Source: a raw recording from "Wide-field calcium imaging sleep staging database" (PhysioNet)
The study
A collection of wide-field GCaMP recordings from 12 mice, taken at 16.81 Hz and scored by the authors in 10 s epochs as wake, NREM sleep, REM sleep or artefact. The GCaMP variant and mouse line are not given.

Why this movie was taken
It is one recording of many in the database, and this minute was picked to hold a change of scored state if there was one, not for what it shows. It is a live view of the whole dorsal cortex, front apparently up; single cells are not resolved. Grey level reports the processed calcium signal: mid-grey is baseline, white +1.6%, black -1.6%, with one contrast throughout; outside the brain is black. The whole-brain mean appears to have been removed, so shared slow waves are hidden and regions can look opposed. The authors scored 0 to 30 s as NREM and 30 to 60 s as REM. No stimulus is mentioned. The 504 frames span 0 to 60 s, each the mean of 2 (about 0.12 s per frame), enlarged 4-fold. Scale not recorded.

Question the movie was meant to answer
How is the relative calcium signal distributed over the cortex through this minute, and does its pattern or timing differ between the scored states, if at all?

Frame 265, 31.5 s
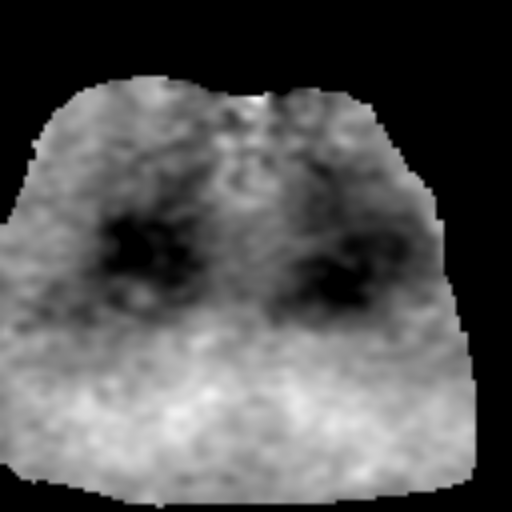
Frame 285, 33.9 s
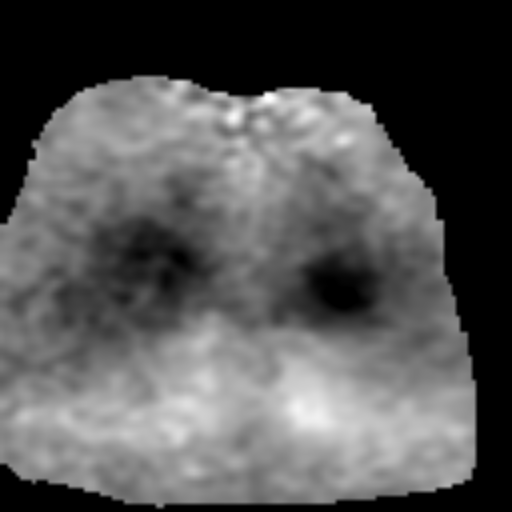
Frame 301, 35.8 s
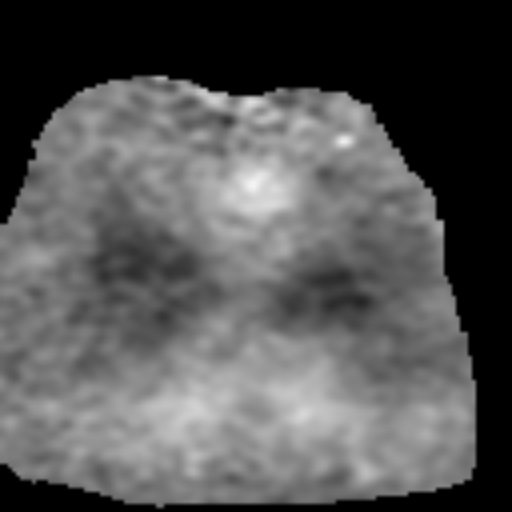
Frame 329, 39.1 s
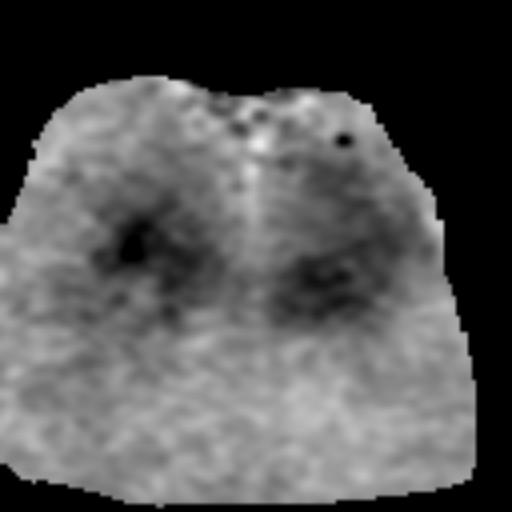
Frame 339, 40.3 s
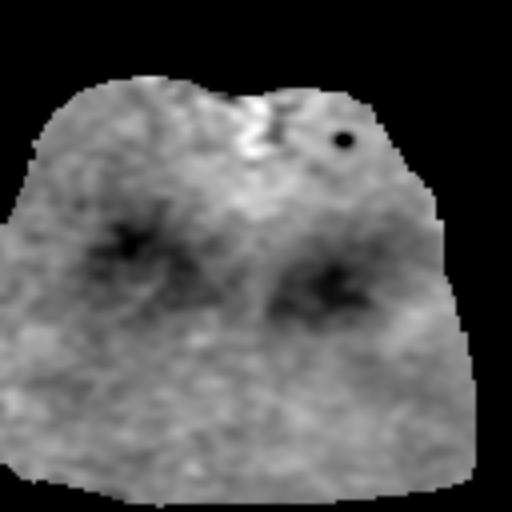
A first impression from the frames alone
Two posterior activations in one REM bout: the first bilateral, the second strongly right-sided. Seen: at 31.5 to 34.1 s the posterior high zone is nearly symmetric, whereas at 44.4 to 49.5 s the right side becomes a broad block (about +1.2% at 46.0 s in the notes) and the left has only a smaller, weaker medial patch. A frontal-motor phase separates them. Inference: REM posterior drive may come in successive episodes that can recruit one hemisphere more, for example with directional eye movements or brainstem-geniculate phasic input. Slow haemodynamics or an optical change between the episodes could also produce the asymmetry.

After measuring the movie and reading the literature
Second REM activation is right-sided, unlike the first
In one minute of sleep imaging, the back of a mouse's cortex brightened twice during REM sleep, nearly equally on both sides the first time and mostly on the right the second time, but this mouse's right side swings more widely in all four of its recordings and the balance was already drifting rightwards, so the cause is not known.

Two tests that the idea of lateralised REM drive needs, eye tracking and reflectance correction, cannot be run here. One that could be run, whether side changes between bouts or mice, came out against it: 0 of 3 other REM movies show the full sequence and none turns left.

The observation itself is right. After the change to REM, posterior cortex of mouse Ms2 brightens twice. The first event (31-36 s) starts on both sides within 0.3 s; the second (42-52 s) is a broad right block with a weaker left medial patch. Right/left averages are +0.88/+0.76%, then +1.05/+0.30%; mirror asymmetry goes from 0.08 to 0.51; the rise ratio is larger in the second event in 12 of 12 box placements, and the right side fills from medial to lateral over two seconds.

Part of this belongs to the mouse, not the moment. In 4 of 4 Ms2 movies the right signal has larger variance, upward and downward, in wake, NREM and REM, and similar right-block maps occur outside REM. This is a larger swing, not constant dominance: 5 s means are right-larger only 56-79% of the time.

Gain does not explain everything. Using the gain of the other three movies, the right residual is -0.37 in the first event and +0.58 in the second. But it was already -0.49 before REM and stays +0.38 at 50-60 s, so this is partly a slow rightward shift, not two cleanly different events. The same late-REM excess occurs in fc9 (+0.61) and not in the two Ms2 movies without REM (+0.17, +0.18): 2 of 2 against 0 of 2, one mouse.

The cause is untested. The extra component is slow and carries no added fast fluctuation, so blood volume, which changes greatly in mouse REM (PMC7758068), remains possible. Against it, vessel-like texture barely grows. A small optical spot brackets the event, but its timing does not follow the asymmetry. Whole-brain mean subtraction cannot create a side difference; undocumented regression or filtering might add drift.

The nearest opened paper, PMC9653484, already reports waxing REM occipital-retrosplenial activation in mice linked to eye-movement bursts and pontine waves, with generally symmetric components. What is left is the laterality change. Side dominance in REM is known in lizard claustrum (PMC10097603). The dataset's own paper was not found.

Verdict: a real asymmetry in one bout of one mouse, resting on a standing right bias and a slow shift; a modest lead for eye tracking with reflectance correction.

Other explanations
1. Slow haemodynamics making the extra right component (about 35%; may coexist with the best explanation). For: slow, persisting after the event; shared fast fluctuations on the right do not increase (0.053%, against 0.100% in NREM and 0.064% in event 1); REM brings large slow vasodilation (PMC7758068). Against: fine-scale texture barely changes (0.076 to 0.082); area-like borders. Interhemispheric blood-volume correlation rises in sleep, which argues against one-sided change. Reflectance test cannot be run.
2. Optical or movement change (about 12%). For: an anterior-right spot flips at 37.7-39.5 s and recovers after 52 s, bracketing event 2; whole-minute correlation with right-minus-left -0.71. Against: sides near equal at 40-43 s with the spot flipped; within 43-52 s the correlation is +0.50; asymmetry outlasts the recovery; right frontal cortex near the spot does not brighten (-0.43 right, -0.24 left in event 2), though it is not perfectly flat.
3. Lateralised REM drive, eye-direction or PGO linked (about 15%). For: event-specific excess, outward spread, late-REM shift in 2 of 2 Ms2 REM movies. Against: same side each time; no left-dominant REM event; 0 of 2 other mice show the sequence. Eye test cannot be run.
4. Box placement, noise or clipping (under 3%): checks.

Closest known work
Nearest: PMC9653484 (opened by passages), mouse widefield GCaMP6s. Same: retrosplenial/visual activation dominates REM, waxes, wanes and spreads, rises with eye-movement bursts and after pontine waves, appears in other states; global signal removed. Differs: components called 'generally symmetric across the two hemispheres'; no laterality change in the passages read. Caption of Fig. 4c ('dynamic change of the spreading activity during REM sleep') might show asymmetric frames; figure not seen. Left as new: only the change of laterality between two events.
PMC10097603 (opened by passages): lizard claustrum; side dominance within REM, switching about once per episode, from midbrain competition. Related idea; different animal, structure and time scale; no side switch is seen here.
PMC7758068 (opened by passages): large slow vasodilation in mouse REM and higher interhemispheric correlation in sleep; somatosensory, not visual.
PMC8615877, PMC6220670 (abstracts only): human eye-movement-locked visual/retrosplenial activation; no lateral claim there.

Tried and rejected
Projection, averaging or excerpting: two-frame averaging (0.12 s) cannot make a 10 s event; clipping is negligible; subtracting one whole-brain mean cannot create a left-right difference, but pixelwise regression, slow filtering or baseline choice could contribute to the drift and is untested. Excerpting one minute hides whether the shift continues. Wrong midline (best axis x 62-63, tilt 0-1 degree). Fixed gain alone. Spot as cause. Alternation of side: not found in fc9. Faster activity on the right in event 2: not found, although the same measure finds a clear NREM increase. My own earlier wording that the right side always dominates: withdrawn. A pre-decoded folder (other5) that I had not opened was not used.

